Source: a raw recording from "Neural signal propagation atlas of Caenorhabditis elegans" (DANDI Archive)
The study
The authors activate head neurons one at a time with a cell-sized two-photon spot in immobilized but awake C. elegans, image calcium across the head, and compare how activity propagates with the anatomical wiring.

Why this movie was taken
It is one excerpt of many recordings (113 wild-type-background animals, stimulated about every 30 s) collected to map signalling between neuron pairs; it was not chosen for what it shows. Worm 107 is an L4 larva, strain AML462, with nuclear GCaMP6s (brighter = more calcium) and the light-activated actuator GUR-3/PRDX-2 throughout its neurons. Left: fluorescence. Right: change against the first 7 s, orange up, blue down, saturating at +/-100%. A ring marks the laser's aim from 3 s before each pulse, red during it. Pulses: AVJR at 7.7-8.2 s, URXL at 38.4-38.9 s. The clip runs 0-59 s, 119 frames, 2 volumes/s. Each frame is a maximum projection of about 25 planes, so depth is lost and nuclei can overlap. Right-panel frames are averaged with the one before. Motion and bleaching are uncorrected; movement gives paired orange and blue edges. A flash only during a pulse can be laser artefact. Scale is not recorded; the picture may be rotated or mirrored.

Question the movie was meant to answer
Does calcium change in the targeted neuron or in other head neurons after each pulse, and if so where, when and in which direction?

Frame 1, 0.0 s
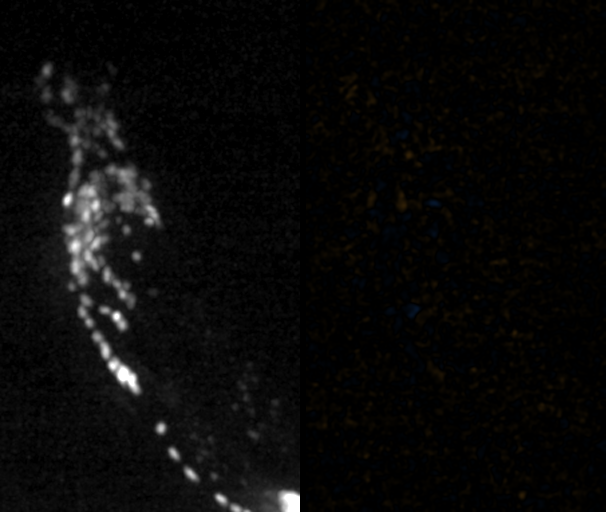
The head nervous system of this L4 worm is near its resting baseline, and each bright spot is a neuron's nucleus carrying GCaMP6s. Faint nuclei near the nose lead back to the crowded ganglia around the nerve ring, the neuropil where most head neurons make contact. A single file of nuclei continues toward the body, probably the retrovesicular ganglion and ventral cord motor neurons. The dark gap beside the ganglia is probably where the pharynx lies. The intense patch at the frame edge cannot be identified here.

Head neurons signal through chemical synapses, gap junctions and diffusible peptides, mostly with graded potentials. Depolarization opens calcium channels, and nuclear GCaMP follows with a lag, so it reports slow activity better than fast events. Static brightness differs with expression as well as calcium, so a bright nucleus is not necessarily an active one.

The laser will drive GUR-3/PRDX-2 first in AVJR, an interneuron, then in URXL, known from other work as a tonic oxygen sensor. Any response could stay in the target or reach partners, as a rise or a fall.

No aim ring is present yet. The difference signal shows only faint, scattered flecks of both signs, consistent with noise, slight movement or small spontaneous fluctuations, with no strong coordinated activity.

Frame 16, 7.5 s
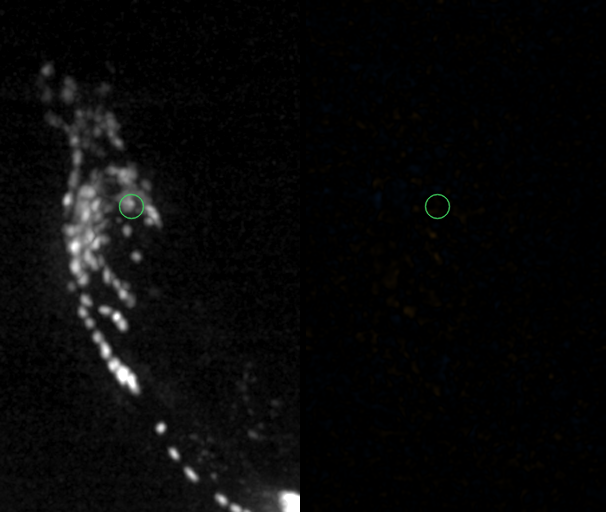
The head network stays near its resting state as AVJR is about to be driven, so this is the reference for judging the first pulse. GUR-3/PRDX-2 has not yet been activated and the ring still only marks the aim. The aim encloses a dim nucleus in the ganglion across the gap from the densest cluster, but crowding means it need not be AVJR. That nucleus brightens by about half within the first 2-3 s and then holds steady, so this small rise came before any light.

Elsewhere, most nuclei hold their brightness. One bright nucleus at the outer edge of the dense ganglion dims by about a fifth after 4 s, with a matching weak decrease in the difference signal. This could be a spontaneous fall in calcium, as awake worms' neurons remain active, but slight movement in depth could look the same. A few nuclei farther back show weak increases. All these changes precede the pulse, so if they continue they should not be credited to AVJR.

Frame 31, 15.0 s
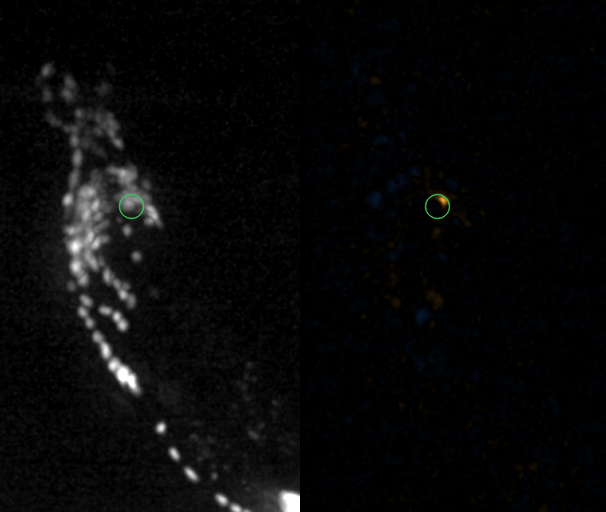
Calcium is now rising in a small nucleus at the edge of the targeted spot, probably AVJR responding to its pulse. The rise starts at 9.5-10 s, 1.5-2 s after the light, has nearly doubled the nucleus's brightness by 12 s and has more than doubled it by 15 s, nearly 7 s after the light ended, so it is not a laser flash. A faint brightening during the pulse lay on this same side of the ring, which fits the light having reached this cell. No matching decrease lies beside it, which argues against movement. GUR-3/PRDX-2 probably depolarizes the cell and lets calcium in, with gradual buildup and nuclear GCaMP lag slowing the rise. The dimmer central nucleus in the ring has not changed.

No comparably strong rise appears elsewhere. In the opposite direction, one bright nucleus of a posterior pair starts to dim at about 10-11 s and has lost roughly a quarter of its fluorescence by 15 s. Its neighbour has barely changed, so a sideways shift fits poorly; a fall in calcium is likely, though a change in depth is not excluded. It could be inhibition downstream of AVJR or spontaneous, and one trial cannot separate these. The outer nucleus in the dense ganglion continues the decline that began before the pulse.

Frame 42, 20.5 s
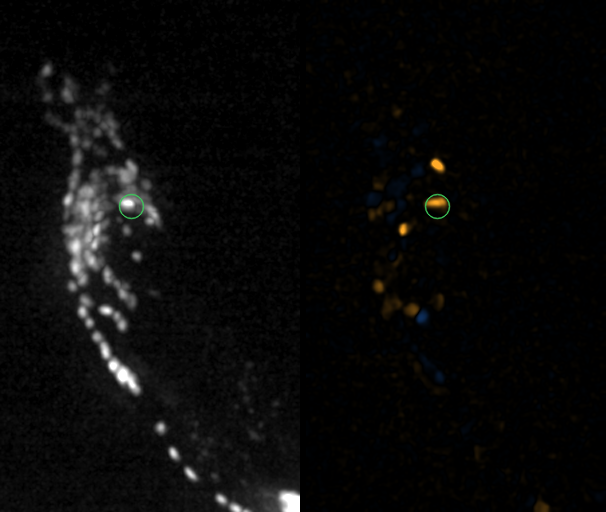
Calcium activity is no longer confined to the early responder: from 16-17.5 s, 8-9 s after the light, a group of neurons switches on almost together. The more central nucleus inside AVJR's ring starts first, at about 16 s, doubles within 3 s and becomes clearly bright. The edge nucleus, probably AVJR, meanwhile stops climbing and holds. Its separate start, place and time course indicate two neighbouring neurons responding in turn, not two phases of one cell.

The nucleus just anterior to the target and one across the gap in the dense ganglion begin rising at 16.5-17 s and are strong by 19.5 s. Several other dense-ganglion and posterior nuclei rise more weakly from 17.5-18.5 s, and a ventral cord nucleus near the frame edge, probably a motor neuron, joins at about 17.5 s. The body barely shifts in plane, and the brightest rises lack matching decreases, so calcium entry is more likely than movement. The dimming nucleus of the posterior pair is now at half its starting brightness while its neighbour begins to rise.

Delayed propagation from AVJR is possible, but near-synchronous recruitment reaching the ventral cord could equally be a spontaneous change of network state.

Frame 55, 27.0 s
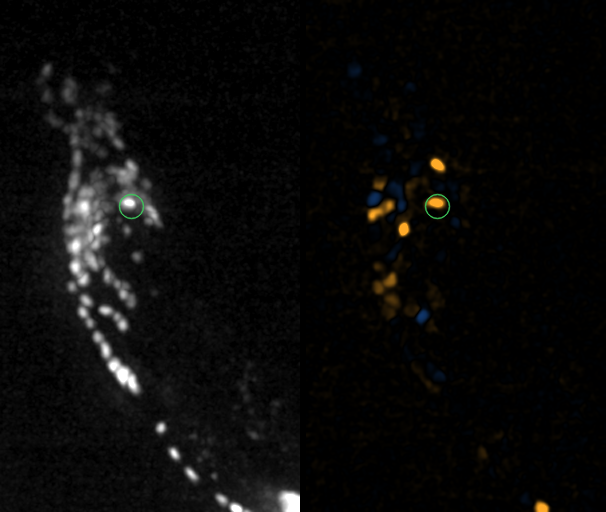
The recruited neurons are now holding calcium high, while the probable AVJR nucleus at the target's edge is already recovering: its increase has roughly halved from its 15-17 s peak. The compact bright oval in the ring is the central nucleus recruited at 16 s, which now outshines the fading edge cell and saturates the display. The nucleus just anterior and the one across the gap are at their peaks, almost 19 s after the light ended. Sustained depolarization with continued calcium entry is likely in these cells, since slow GCaMP decay alone would show decline. That they stay active as the edge cell fades suggests the group no longer depends on it.

Recruitment continues in the dense ganglion, where one nucleus has doubled in brightness and its neighbours keep climbing. Between them the outer nucleus has lost almost half its starting fluorescence, and the dimming cell of the posterior pair has lost half. In-plane shifts are far smaller than a nucleus, so these falls are probably calcium decreases, through inhibition or lost excitation, with a change of depth not excluded. The ventral cord nucleus near the frame edge has also become strong and stays put, so it is probably an active motor neuron.

Such slow, persistent activity fits a network state change, with AVJR's causal role still unproven.

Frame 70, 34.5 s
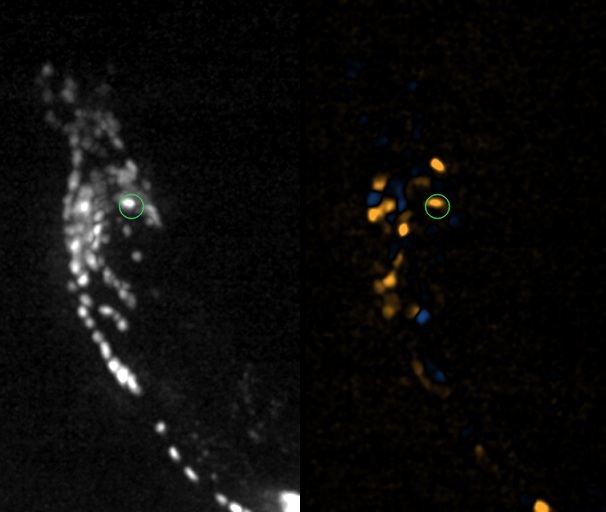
The network holds its altered state while its members diverge. The early responder at the edge of AVJR's target, probably AVJR, has lost most of its rise and stands about 40-50% above baseline, 26 s after the light. This fading narrows the ringed signal, because the central neuron beside it stays bright enough to saturate the display. Waning depolarization and calcium clearance probably end the edge cell's response. The nucleus just anterior has also passed its peak and lost about a fifth to a quarter of its brightness, while the one across the gap has declined only slightly.

Meanwhile, the outer dense-ganglion nuclei keep strengthening and one posterior nucleus, rising since about 23 s, has doubled. A further nucleus between the anterior cell and the dense ganglion, close to the coming URXL target, has crept up by about half since 23 s. Bleaching cannot produce these rises, so ongoing circuit activity is more likely than passive decay of one evoked response. The outer dense-ganglion nucleus and one cell of the posterior pair have each lost more than half their fluorescence. In-plane displacement is too small for that, so lower calcium is probable. Paired edges among the brightest nuclei leading into the ventral cord still look like displacement.

URXL's pulse will therefore arrive in an already active network, so its effects must be judged against this changing state.

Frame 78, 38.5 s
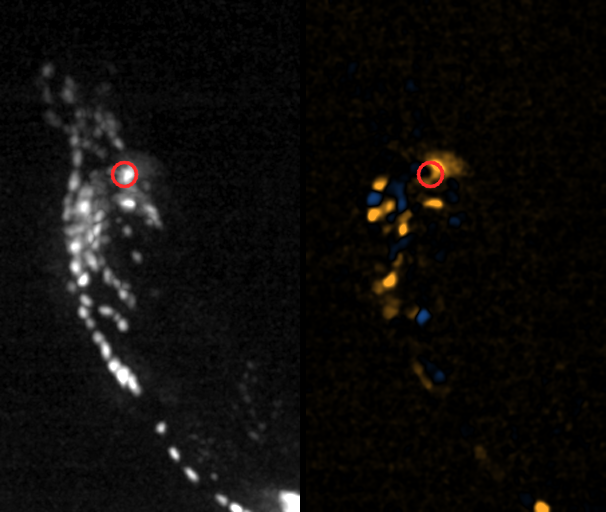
URXL has only just begun to receive its activating light, so no calcium response can be credited to it yet. The new brightness spreads as a haze well beyond one nucleus and appears abruptly at the pulse, whereas the early response to AVJR's pulse took about 2 s to start; this looks like laser artefact. Its brightest part lies toward the target's outer edge, suggesting that the light falls slightly off the ring's centre.

Before the pulse, from 36 to 38 s, the nucleus in the centre of URXL's target stayed at baseline. The anterior nucleus at its edge, recruited after AVJR's pulse, was still above baseline but had already lost about half of its peak rise, so its decline began without URXL. The nucleus on the target's body-side edge was doing the opposite, creeping up to 1.7 times its starting brightness. Both trends predate the light.

The rest of the network holds its earlier pattern: the central neuron in AVJR's former target remains strongly raised, the probable AVJR nucleus beside it is close to baseline, and increases and decreases persist in the dense ganglion. A genuine response to URXL must outlast the flash or add a new change.

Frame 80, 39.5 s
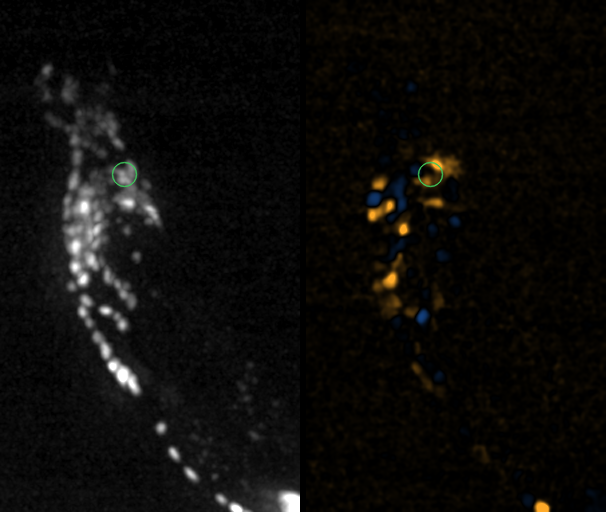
URXL's light has just ended, and its neuron shows no calcium response that can yet be separated from the pulse. The broad haze is gone from the raw fluorescence by 39.5 s, supporting laser artefact, and the target's nuclei are back at their pre-pulse level. The weaker spread left in the difference signal is expected because averaging carries the pulse frame forward. A GUR-3/PRDX-2-driven rise could take seconds to build.

The central neuron of AVJR's former target dips at 39.0-39.5 s, as do several unrelated nuclei at 39.5 s. Similar shared dips occurred at about 10 s and 35 s, without URXL's light, and the head hardly moves in plane. A small change in depth or sampling between volumes explains them better than inhibition by URXL or a twitch provoked by the light. The dense ganglion and brightest posterior neurons otherwise keep their pre-pulse pattern, so no propagation is evident.

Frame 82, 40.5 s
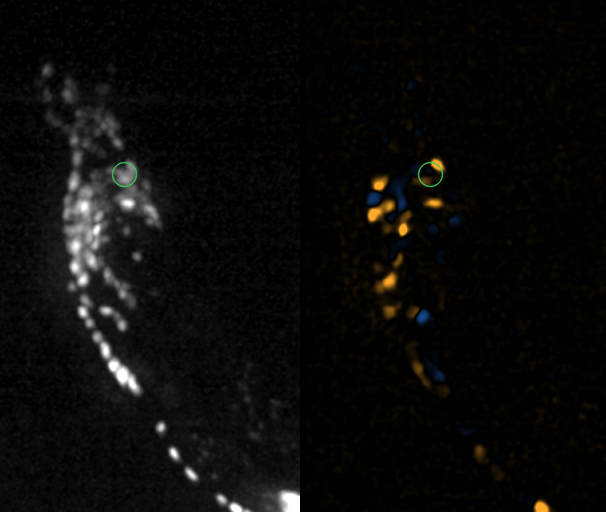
The network has returned to its pre-pulse pattern, and 1.6 s after its light ended URXL still shows no separable calcium response. The haze is gone from the difference signal by 40.0 s, confirming that it was laser artefact. What remains is the compact, raised nucleus at the target's anterior edge, which was active and already declining before the pulse, while the target's centre stays near baseline. In raw fluorescence that anterior cell is well below saturation, so a strong new rise in it would show; none does. GUR-3/PRDX-2 may simply need longer, as the response to AVJR's pulse also began with a delay.

The central neuron of AVJR's former target is again a compact, elevated oval. So quick a recovery from its dip fits a brief sampling or depth fluctuation better than inhibition by URXL. Several weak posterior changes also fade, while the ventral cord neurons that strengthened earlier stay raised. The dense ganglion keeps its earlier increases and decreases, so there is still no evidence of propagation from URXL.

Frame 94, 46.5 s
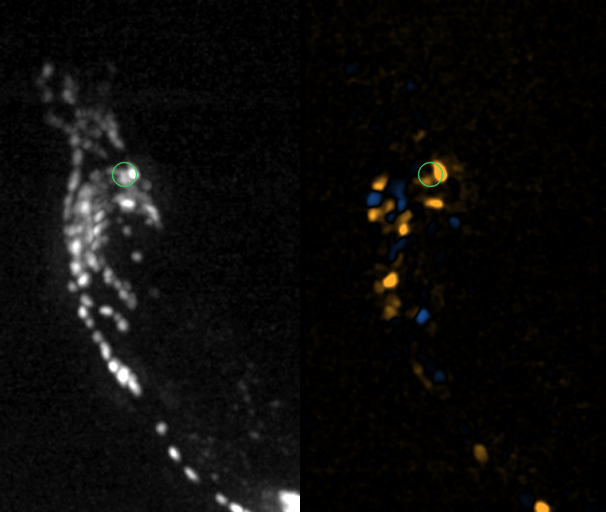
Calcium is now rising in a nucleus within URXL's targeted spot, most likely URXL's own delayed response. The rise begins at about 42-43 s on the body-side flank of the declining anterior nucleus, steepens at 44-45 s and makes the nucleus plainly bright by 46.5 s, more than 7 s after the light ended. That excludes laser flash, and the absence of a matching decrease or head shift argues against movement. The responder lies toward the side of the ring where the flash was brightest, which supports its being the cell hit. Slow GUR-3/PRDX-2 depolarization plus nuclear GCaMP lag could explain the delay. The nucleus in the target's centre also brightens by about two-fifths, but light from the neighbour may contribute.

A second neuron, farther toward the nose, rises over the same seconds. It was flat until about 41-42 s and is 60-70% brighter by 46.5 s. It did not light up during the pulse and lies well clear of the target, so scattered light is unlikely. It is the first candidate partner of URXL, but the two onsets cannot be ordered and one trial cannot exclude coincidence.

The central neuron of AVJR's former target stays elevated, one dense-ganglion nucleus begins to decline, and one posterior nucleus stays strong.

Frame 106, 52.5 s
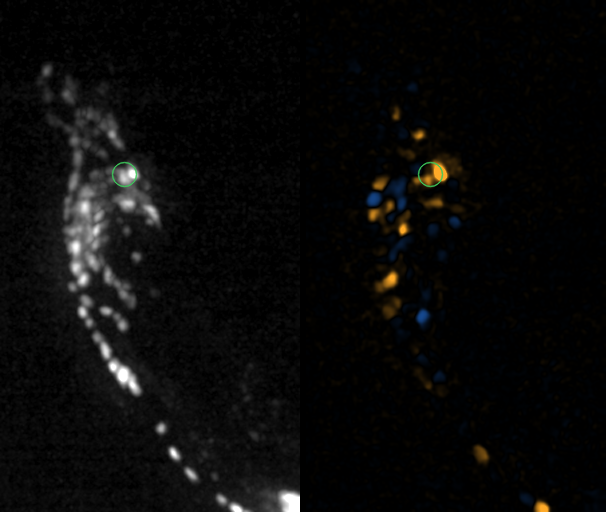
URXL's probable nucleus is holding calcium high rather than recovering. It saturates the raw display through 52.5 s, about 13.5 s after the light ended, but its unsaturated flank has stopped climbing since about 47-49 s, so the rise has probably reached its plateau. Lasting depolarization is likely, though indicator lag contributes and neighbours merge with it.

The nose-side neuron that began rising with it continues smoothly to about 2.3 times its pre-pulse brightness. Its climb lasts several seconds beyond URXL's plateau and is not tied to any displaced frame, so it is a real calcium increase and not scattered light or movement. It is a plausible delayed partner of URXL, through synaptic or peptide signalling, but without a repeat a spontaneous rise remains possible. The nucleus on the target's body-side edge also keeps climbing, but it had been doing so since about 23 s and cannot be credited to URXL.

The central neuron of AVJR's former target dips at 49.0-49.5 s, recovers by 50-50.5 s and drops again at 52.0-52.5 s. Many unrelated nuclei dim in the same volumes without in-plane movement, so depth or sampling changes explain the dips better than inhibition by URXL. The dense ganglion largely keeps its pattern.

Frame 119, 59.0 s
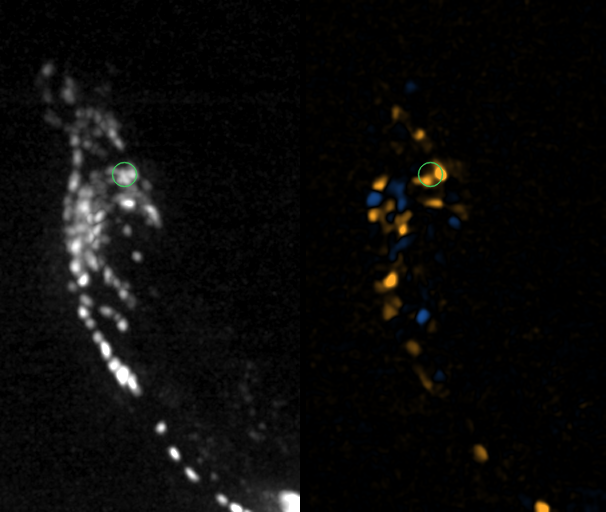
URXL's probable nucleus now begins to recover. Its unsaturated flank fades after about 54.5 s, its core drops below saturation from about 57 s, and it is much less distinct by 59 s, although a jump in sampling in the last frame exaggerates the final step. Its halo shrinks with it, supporting scattered light. Waning depolarization and calcium clearance probably drive the decline, 20 s after the light ended.

The nose-side neuron that rose with URXL remains at about 2.3 times its pre-pulse level, so it outlasts the target's peak. A third raised spot, on the target's body-side edge toward the dense ganglion, has climbed almost steadily since about 23 s to nearly 2.5 times its starting brightness. Slow displacement fits that poorly, and its early start rules out URXL as the trigger. The anterior nucleus beside it has meanwhile faded to less than a third of its peak rise, a decline that also began before URXL's pulse.

The central neuron of AVJR's former target is weaker than before but flickers with other nuclei, and the dense ganglion keeps its mixed pattern. Both targets thus probably showed slow calcium rises. Other neurons changed after AVJR's pulse, and one nose-side neuron rose with URXL, but causal propagation remains unproven.

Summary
Head neurons communicate through synapses, gap junctions and peptides, and nuclear GCaMP6s reports the slow calcium changes that follow. The network was near baseline until AVJR's pulse (7.7-8.2 s). A nucleus at the edge of the target, probably AVJR, began rising at 9.5-10 s, more than doubled by 15 s and faded to near baseline by 38 s. From 16 to 17.5 s a separate group switched on almost together: the central nucleus in the same ring, one just anterior, one across the gap, dense-ganglion nuclei and a ventral cord nucleus. Much of this pattern persisted to 59 s, while a few nuclei lost over half their fluorescence.

URXL's pulse (38.4-38.9 s) therefore reached an already active network. Its haze was laser artefact. URXL's probable nucleus rose from 42-43 s, was bright by 45-46.5 s and faded after 54.5 s. A nose-side neuron rose over the same seconds and stayed high. GUR-3/PRDX-2 depolarization probably drove both delayed target responses; targeted cells in other worms of this dataset also rose seconds after their pulses.

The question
The movie answers it partly. Calcium probably rose in both targets: AVJR from 9.5-10 s and URXL from 42-43 s. Overlapping nuclei leave both identities uncertain. After AVJR's pulse, one posterior nucleus fell from 10-11 s, a group rose from 16-17.5 s and others from about 23 s. These could be propagation or a spontaneous change of state; one trial cannot separate them. After URXL's pulse, the clearest change outside the target is the nose-side neuron, flat until about 41-42 s and 2.3 times brighter by 52.5 s. It is a candidate partner, unproven without repeats. The rising spot at the target's body-side edge began at about 23 s, so URXL did not start it.

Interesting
The probable AVJR cell peaked just as its neighbour and the wider group switched on, then faded while they stayed active. AVJR may have tipped the network into a lasting state, or the state may have changed by itself. The timing is fairly secure, the cause is not. Repeated and sham pulses, with AVJR silenced in some trials, would test it.

In a posterior pair, one bright nucleus began falling at 10-11 s, alongside AVJR's rise, and ended about 70% lower; its neighbour rose only later and returned to baseline by 59 s. Because the two changes separated in time and the head barely moved in plane, displacement fits poorly; inhibition or lost excitation is possible. Confidence is moderate. A calcium-insensitive nuclear reference with three-dimensional tracking would test it, followed by blocking inhibitory transmission.

The nose-side neuron's onset matches URXL's within about a second, and it kept climbing after URXL levelled off. Confidence that it rose is high; that URXL drove it, low. NeuroPAL identities and repeated URXL pulses, with and without synaptic and peptide release, would test it.

